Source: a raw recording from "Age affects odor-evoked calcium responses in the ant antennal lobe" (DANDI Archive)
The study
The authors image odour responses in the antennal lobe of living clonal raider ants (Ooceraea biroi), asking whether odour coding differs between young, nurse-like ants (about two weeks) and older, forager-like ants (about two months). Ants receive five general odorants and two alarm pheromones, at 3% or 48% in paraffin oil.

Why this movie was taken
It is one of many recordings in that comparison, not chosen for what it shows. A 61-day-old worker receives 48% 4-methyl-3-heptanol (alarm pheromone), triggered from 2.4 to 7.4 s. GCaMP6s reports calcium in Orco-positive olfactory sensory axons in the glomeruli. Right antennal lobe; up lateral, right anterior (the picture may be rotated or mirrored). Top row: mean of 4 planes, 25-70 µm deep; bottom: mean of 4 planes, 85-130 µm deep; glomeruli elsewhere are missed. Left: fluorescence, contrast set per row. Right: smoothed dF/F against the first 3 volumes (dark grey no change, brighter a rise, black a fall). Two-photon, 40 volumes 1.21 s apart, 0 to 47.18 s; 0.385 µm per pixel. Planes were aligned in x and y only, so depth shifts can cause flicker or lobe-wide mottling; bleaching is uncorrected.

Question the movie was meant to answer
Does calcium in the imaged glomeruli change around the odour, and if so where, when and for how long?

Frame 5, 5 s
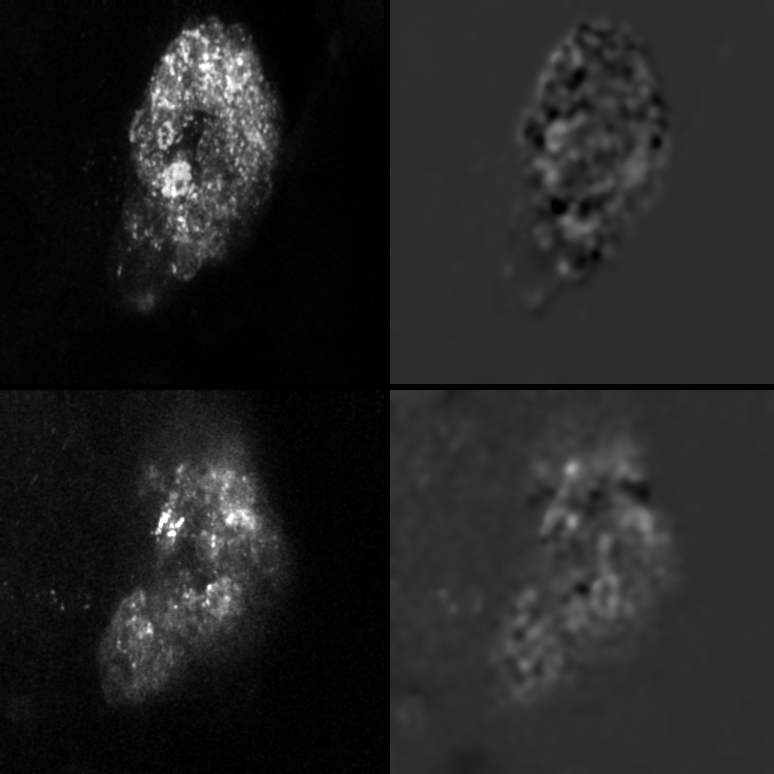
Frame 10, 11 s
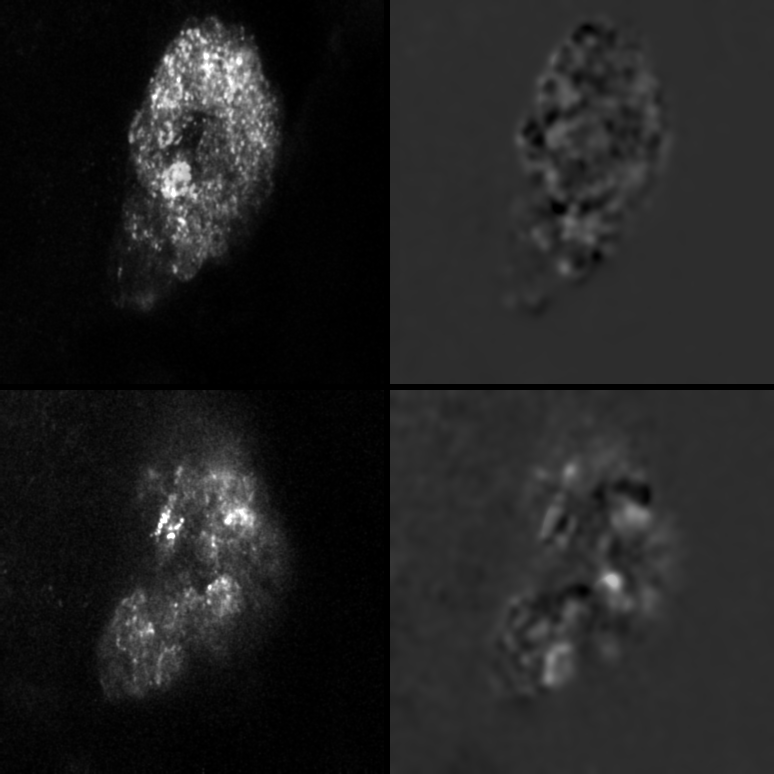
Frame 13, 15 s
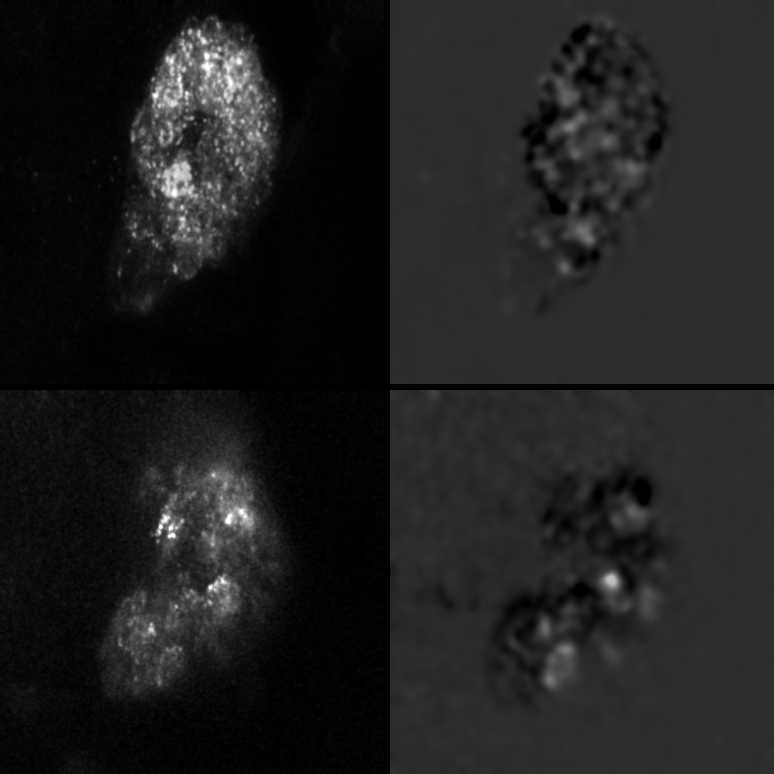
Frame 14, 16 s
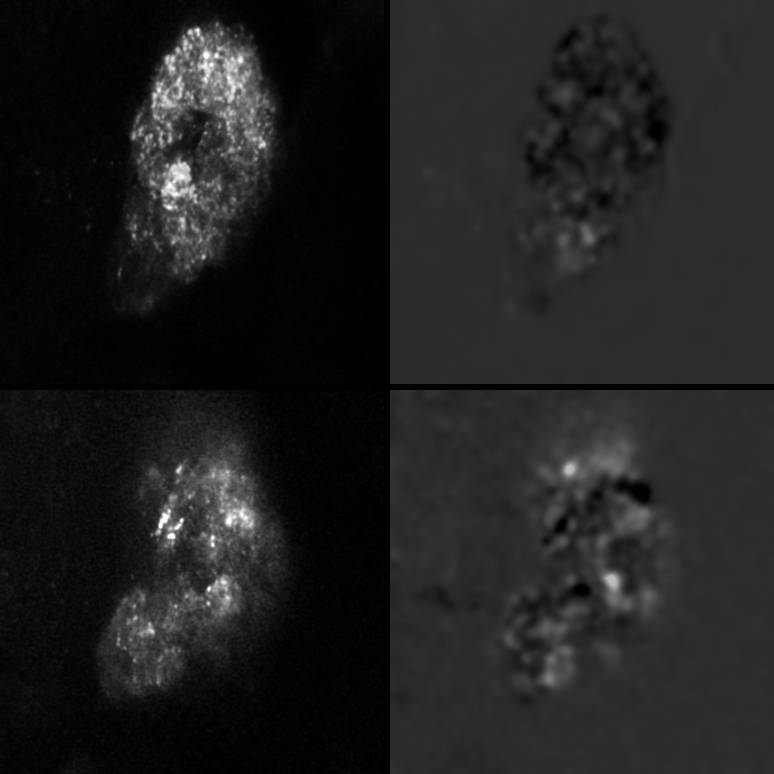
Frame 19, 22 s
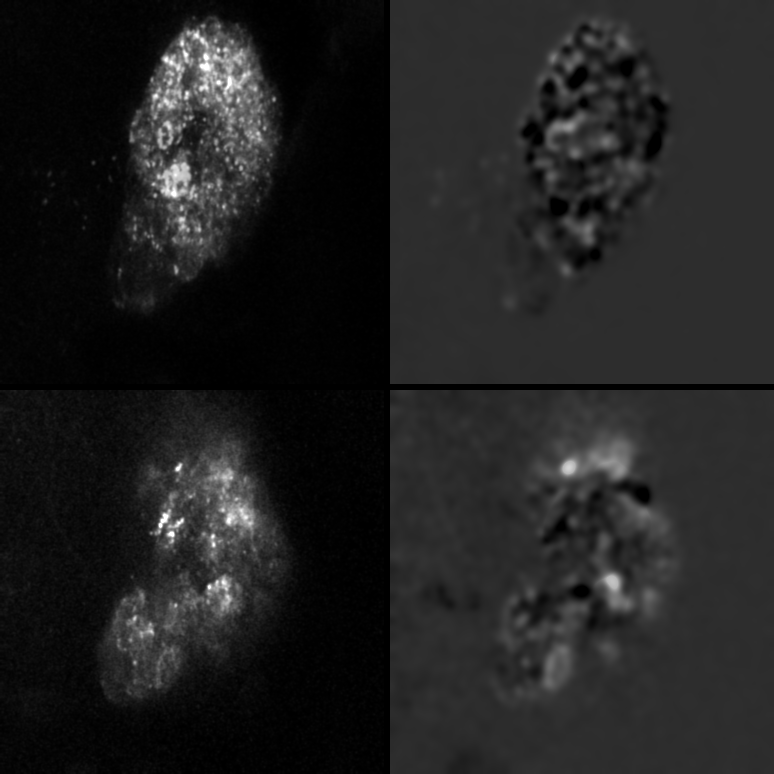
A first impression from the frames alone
One glomerulus keeps raised sensory-axon calcium long after the alarm pheromone pulse. The frames show a gain appearing by 5 s, plateauing near 80% from about 10 s to beyond 20 s, still near 70% at 35 s, and 20-30% at the end. It persists at 15, 31 and 44 s, when the lobe around it dims. GCaMP6s decay should take only a few seconds once calcium falls, so the input itself, or vapour at the antenna, probably lasts. Prolonged input in one channel would give an alarm signal a short-term trace. A lasting depth change could add to the late part.

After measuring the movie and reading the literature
Ant alarm-scent spot stays bright after the pulse
After a five-second puff of one alarm scent, a small spot in the ant smell centre stayed brighter than before for half a minute or more in all four recordings of that scent, but whether the neurons hold the signal or the scent simply lingers was not tested.

Untested first: there is no measure of odour at the antenna, no spike record, no structural channel and no solvent trial, so why this signal lasts cannot be decided here.

What is seen is firm. After a 5 s pulse of 4-methyl-3-heptanol, a spot at the lateral edge of one deep glomerulus brightens from about 5 s, gains 81% by 10 s and about 105% at 17-18 s, is mostly 50-80% up at 23-35 s and 20-50% after 39 s. Chosen from 7-12 s alone, it is the strongest early spot and still up 0.71 at 29-47 s relative to the lobe. My earlier half-fall at 36 s was made by displaced frames; without them it is 44.8 s.

It repeats in 3 of 3 other heptanol movies, one from this ant and two from other subjects, so 4 of 4. Late lobe-corrected gains are 0.47, 0.69 and 0.54. In the steadiest, 16043008, it never falls to half. In 1 of 1 isopropanol movie from this ant nothing comparable appears nearby (raw early maximum 0.20 against 0.78), though that movie has no independent clear response and moves late. All four heptanol movies are from two-month-old ants at 48%.

Depth motion is not a sufficient account: each late frame exceeds its most similar baseline frame by at least 1.33 times here and 1.21 times in the others. But only three baseline frames exist. Several measurements go the other way. The glomerulus as a whole is below baseline after 39 s. Uncorrected, the repeat in this ant keeps only 0.16 at the end, and a broader region ends at zero. Other early spots also persist in two movies, so persistence is not shown to belong to one channel. And because four planes 15 um apart are averaged, the bright edge may be a different glomerulus above or below.

On cause, two other early spots in this movie fade sooner. Intrinsic persistence would do this; so would lingering odour read by a more sensitive channel. The slow rise past the pulse and the lack of an odour trace in the Methods lead me to favour lingering odour, about 60%, over neural persistence, about 25%. In moths, sustained pheromone responses were attributed to odour on tubing, with a residue probably physiological; prolonged receptor-axon calcium is known in flies.

The source paper, by its captions, plots these time courses and sums frames 6-40, but the text read does not discuss alarm-response duration. What is left as new is a counted description, not a mechanism.

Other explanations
1. Persistence in the neurons (slow receptor inactivation, after-discharge, slow calcium clearance), about 25%. For: unequal decay among spots in one movie. Against or undecided: sensitivity differences predict the same. 
2. Depth motion as main cause of the late part, about 10%. For: spot at an edge, rind brighter than the rest of the glomerulus, whole-glomerulus ROI back at or below baseline late, only 3 baseline frames, main's late scatter SD 0.23. Against: baseline-matched ratios above 1.2 in every late usable frame of all four movies; 16043008 is steady (lobe 0.97-1.07, late SD 0.04) and the gain there lasts to the end. 
3. Lobe or bleaching correction inflating the tail: it does enlarge it. Raw spot values at the end are lower: mean of last 6 frames 0.32, 0.16, 0.29, 0.46, and a broader raw ROI in 16045846 ends at -0.01. So tail size, though not its presence in 3 of 4 movies, depends on correction. 
4. Air-flow or solvent response, about 5%: isopropanol in this ant gives nothing clear within 30 px (lobe-corrected early maximum 0.04; raw 0.20 against 0.78 in main). But that movie contains no independent clear odour response (its bright lateral edge may be motion), so it is a weak negative. 
5. Slow GCaMP6s alone, under 3% (established knowledge: seconds).

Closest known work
PMC11265976 (opened): nearest. Same recordings and, by caption, the time courses of the alarm glomeruli; duration after heptanol is not discussed in the text read. New here is only the counted description of the tail in 4 movies. 
PMC11449909 (opened): moth pheromone receptor neurons; earlier sustained responses attributed to odour sticking to tubing, with some sustained activity, sometimes over 15 min, left in a cleaner device and called probably physiological. Spikes in moths, not ant axonal calcium. 
PMC5960692 (opened): Drosophila receptor-axon calcium; prolonged responses are a recognised class (median 27% in ORNs), with pulses checked by photoionisation; most positive responses end within 20 s. 
PMC4994068 (opened in part): sustained Drosophila OSN activity after strong pulses, lingering odour or intracellular cascade left open. 
PMC10334690: tried, not in the collection.

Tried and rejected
Saturation: at most 12 clipped pixels in the glomerulus. In-plane drift: under 1.3 px apart from top frame 28 and frames 31-32. Half-fall time of 36.3 s: withdrawn, made by displaced frames. Percentile ranks in a check: withdrawn as evidence, because spots were chosen on the same maps; replaced by early-only selection. 'Rind only' as biology: withdrawn, see averaging. 'One glomerulus alone persists': not kept; in 16037200 and 16043008 other early spots last too (x280,y213: 0.74 to 0.45; x293,y184: 0.58 to 0.97), as do edge spots in 16045846, and of all patches with early rise above 0.2, 39-92% per heptanol movie keep over half later, motion-prone edges included. 
Averaging: the deep panel is the mean of 4 planes 15 um apart, while this glomerulus spans about 13 um (35 px). The bright 'rind' could be another glomerulus above or below it, and out-of-plane parts dilute or enlarge dF/F. Averaging cannot easily make the timed rise recurring in 4 heptanol movies, but can misplace it, and rigid xy alignment leaves depth shifts.

